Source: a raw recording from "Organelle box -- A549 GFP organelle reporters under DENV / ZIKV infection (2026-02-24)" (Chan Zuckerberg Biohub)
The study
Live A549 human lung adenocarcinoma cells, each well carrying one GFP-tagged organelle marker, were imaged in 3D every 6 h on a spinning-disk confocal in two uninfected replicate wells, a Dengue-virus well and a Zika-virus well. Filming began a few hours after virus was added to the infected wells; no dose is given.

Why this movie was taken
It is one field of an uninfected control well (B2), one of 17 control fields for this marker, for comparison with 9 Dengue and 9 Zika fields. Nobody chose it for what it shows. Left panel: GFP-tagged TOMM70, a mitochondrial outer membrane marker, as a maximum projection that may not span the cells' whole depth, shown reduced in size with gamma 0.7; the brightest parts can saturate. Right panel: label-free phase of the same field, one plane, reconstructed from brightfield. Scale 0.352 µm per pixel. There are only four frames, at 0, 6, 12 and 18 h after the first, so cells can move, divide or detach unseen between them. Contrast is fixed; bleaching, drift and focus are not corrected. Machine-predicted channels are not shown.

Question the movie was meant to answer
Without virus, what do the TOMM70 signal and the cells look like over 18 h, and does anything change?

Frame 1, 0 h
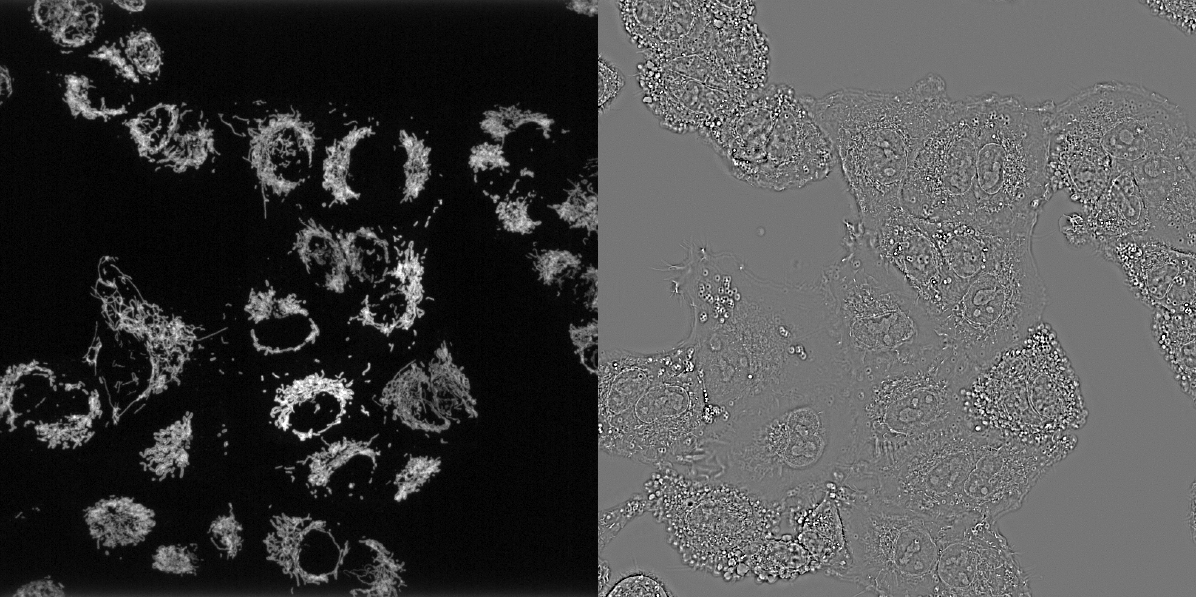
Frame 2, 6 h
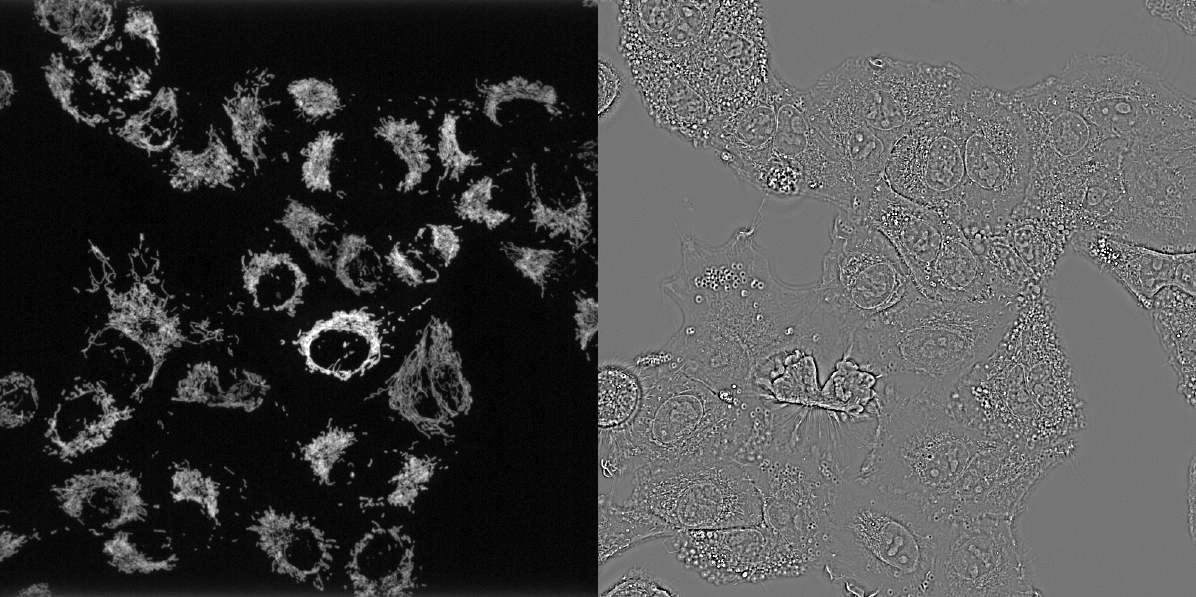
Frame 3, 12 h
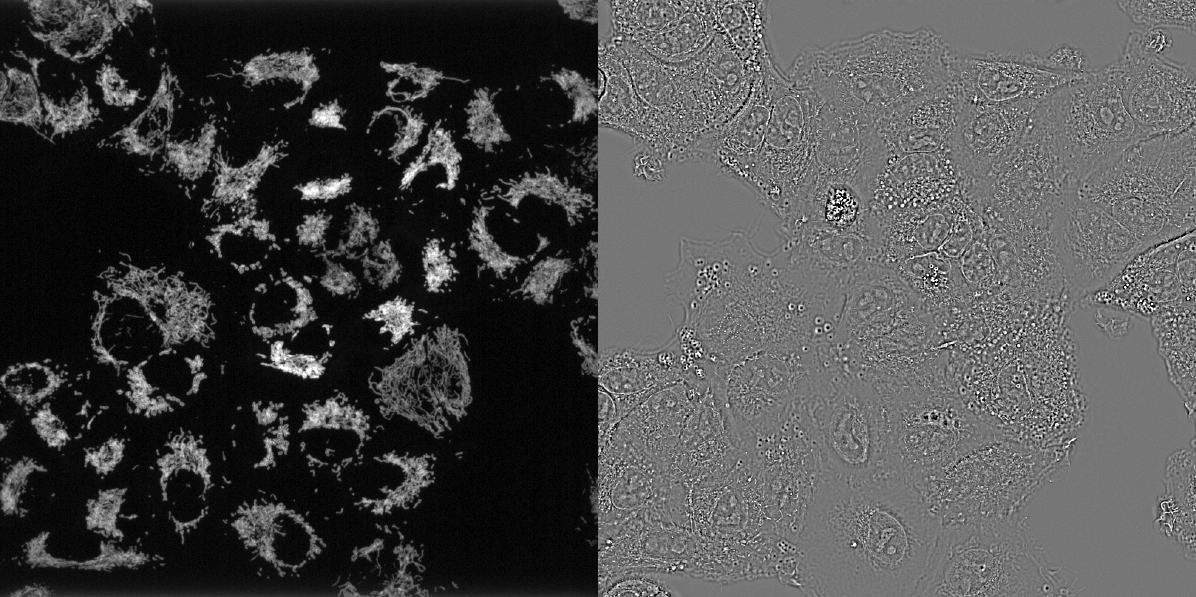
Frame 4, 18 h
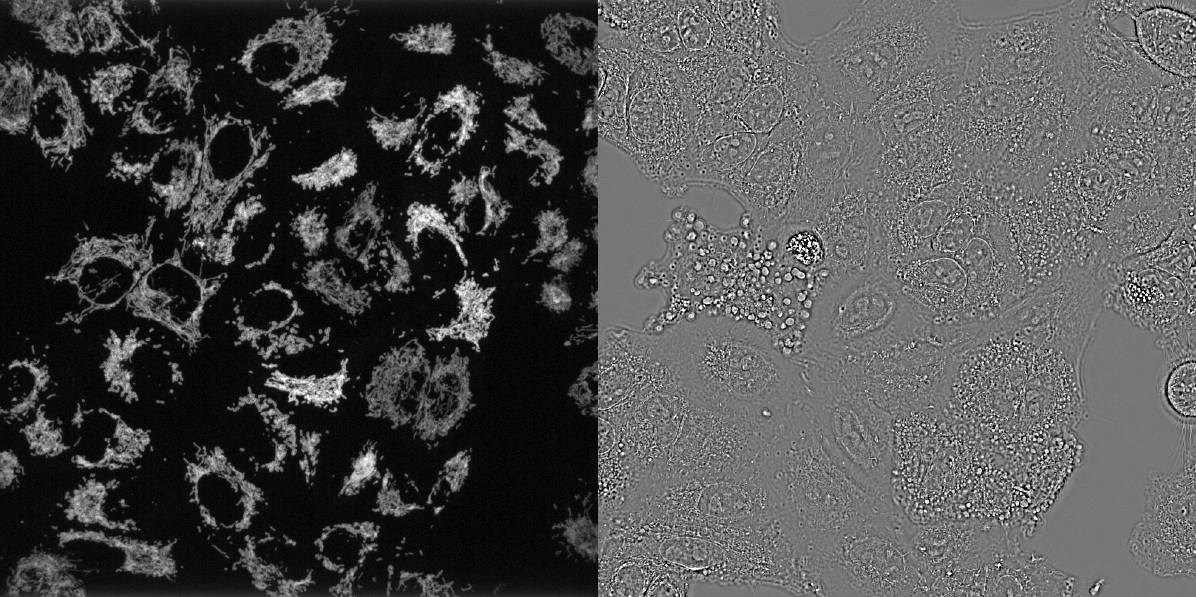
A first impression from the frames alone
A cell carrying vesicles from the start retracts and fills with large vesicles, while its mitochondria stay long and frame two voids. Seen: phase shows clusters of small round vesicles near the gap at 0, 6 and 12 h. By 18 h the margin is drawn in and the cell is packed with larger vesicles of about 2-4 µm. TOMM70 here includes some of the longest threads in the field at 0 and 6 h, and at 18 h thin threads still frame two nucleus-sized voids. Known: swollen endosomes, lysosomes or macropinosomes can produce phase-visible vacuoles, and severe toxic stress often fragments mitochondria. Inference: vesicle traffic failed or was overloaded in a cell already primed for it, while its mitochondria stayed elongated. The long threads may have been passively drawn out between vacuoles. This matters for a virus comparison because the phase change is dramatic in an uninfected well.

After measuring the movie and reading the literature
Uninfected cell covered in probable blebs, not vacuoles
In one uninfected field, a cell with a few small vesicles was replaced by 18 hours by a drawn-in cell or pair with dozens of 2–3 µm bright round bodies that look more like surface blebs than swollen internal vesicles, while its mitochondria stayed thread-like.

Limits first. This is one event, its late state is one frame, and the tests that would decide the cause (membrane or fluid dye, death dye, minute-scale imaging) cannot be run on these data.

Seen: from 0 to 12 h a thin, spread cell carries clusters of small ring-like vesicles near its free edge. By 18 h the margin has drawn in and many bright bodies cover the area. Large bright bodies number 2, 1, 2 and then 35, with a median width of 2.5 µm. Mitochondria remain thread-like: length per free end is at the 98th percentile of field tiles at 0 h and the 89th at 18 h, but only the 74th at 12 h.

The first reader's explanation, overloaded vesicles swelling, is not supported. Early vesicles have dark cores, late bodies are solid bright, and both coexist at 18 h. Fluid-filled compartments should be less dense than cytoplasm (established optics; focus can alter this). TOMM70 is not reduced under 48 bodies, in a test that detects a simulated 20% loss in 80% of runs. The maximum projection means bodies lying above or below mitochondria would also pass.

Surface blebbing fits better, at about 65%. The mean profile resembles that of cells in other movies whose bodies visibly project from the edge. Bleb-like cells appear by eye in 3 of 5 other movies, one of them uninfected. In that uninfected field the bodies fall from 19 to 9, 0 and 1, while a ring-shaped TOMM70 cell nearby stays filamentous; in DENV_1 a covered area persists through four frames with filamentous mitochondria. Against this reading, bodies here are larger than most of those, the protrusion test had no power, and the ZIKV_4 bleb-like cell had clumped mitochondria and was not seen at 6 h, so blebbing here is not always harmless. Reversibility was not observed in the main-movie cell.

The 'two voids' were not there at 12 h: one of about 354–396 µm² becomes two smaller ones, and summed TOMM70 rises 15% against 13% for the field. An unseen division fits, at about 50%; a neighbour or binucleate cell remains possible. Long threads predate the bodies, so vacuoles need not have stretched them.

The nearest paper opened reports 0–5% spontaneous blebbing in untreated HT1080 cells (PMC10778383). Stem cells bleb with energised mitochondria (PMC6414319). Drug-induced vacuolation is known in A549 (PMC9267113). What is left is an A549 example with TOMM70, useful mainly as a caution: such a change occurs in a control field and should not be scored as a virus effect without controls.

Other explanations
1. Swollen endosomes or macropinosomes (first reader): about 13%. For: small vesicles precede; round bodies. Against: opposite contrast to fluid, both classes coexist, no loss of TOMM70 under bodies. Vacuoles lying wholly above the mitochondria would escape the test.
2. Dense internal bodies such as lipid droplets or lamellar bodies: about 12%. For: solid bright contrast, no displacement needed if they lie above mitochondria. Against: bodies seem to bulge at margins; sharp rise in 6 h.
3. Early apoptosis or dying cell: about 10%. For: retraction, bodies, and the ZIKV_4 example with clumped mitochondria. Against: threads persist, no condensed nucleus seen. Fate unseen.
Two nuclei: division about 50%, neighbour joining or overlapping about 35%, binucleate cell about 15%. The void areas and TOMM70 total fit division but are not specific.
Projection, focus or display artefact for the whole change: below 3%.

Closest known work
Nearest opened: PMC10778383 (passages read). 0–5% of untreated HT1080 cells bleb spontaneously; blebbing relates to vimentin distribution and also occurs in mitosis. Same: a minority of untreated cells bleb. Differs: fibrosarcoma, no mitochondrial marker, fast imaging. Left as new: only an A549 example with TOMM70 at 6 h spacing.
PMC6414319 (passages read): freshly plated human embryonic stem cells bleb with bright MitoTracker in cell bodies, not blebs, and no caspase 3/7 signal. Differs: cell type and plating stress.
PMC10329692 (passages read): stressed neuronal cells recover from blebbing; differs in ethanol and fragmented mitochondria.
PMC9267113 (abstract and introduction passages): Jaspine B causes fluid-filled vacuoles and death in A549. Supports the vacuole rival; differs in drug.
PMC6922317 (passages read): label-free imaging of lipid droplets and lipid-rich endosomes; supports the dense-body rival.
PMC6391022 (search opening only, not opened): blebs occur in spreading, cytokinesis and apoptosis.

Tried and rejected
- Protrusion test: no power, visible controls also near zero.
- TOMM70 displacement: first run lacked a control; simulated dimming added, null kept.
- First void segmentation flooded background (about 30,000 µm²), replaced by rays.
- Density map also flags rounded and dividing cells, so patches were not counted as blebbing cells; the 3-of-5 count is by eye.
- Length-weighted skeleton size not used: touching threads merge.
- Virus effect: not tested.

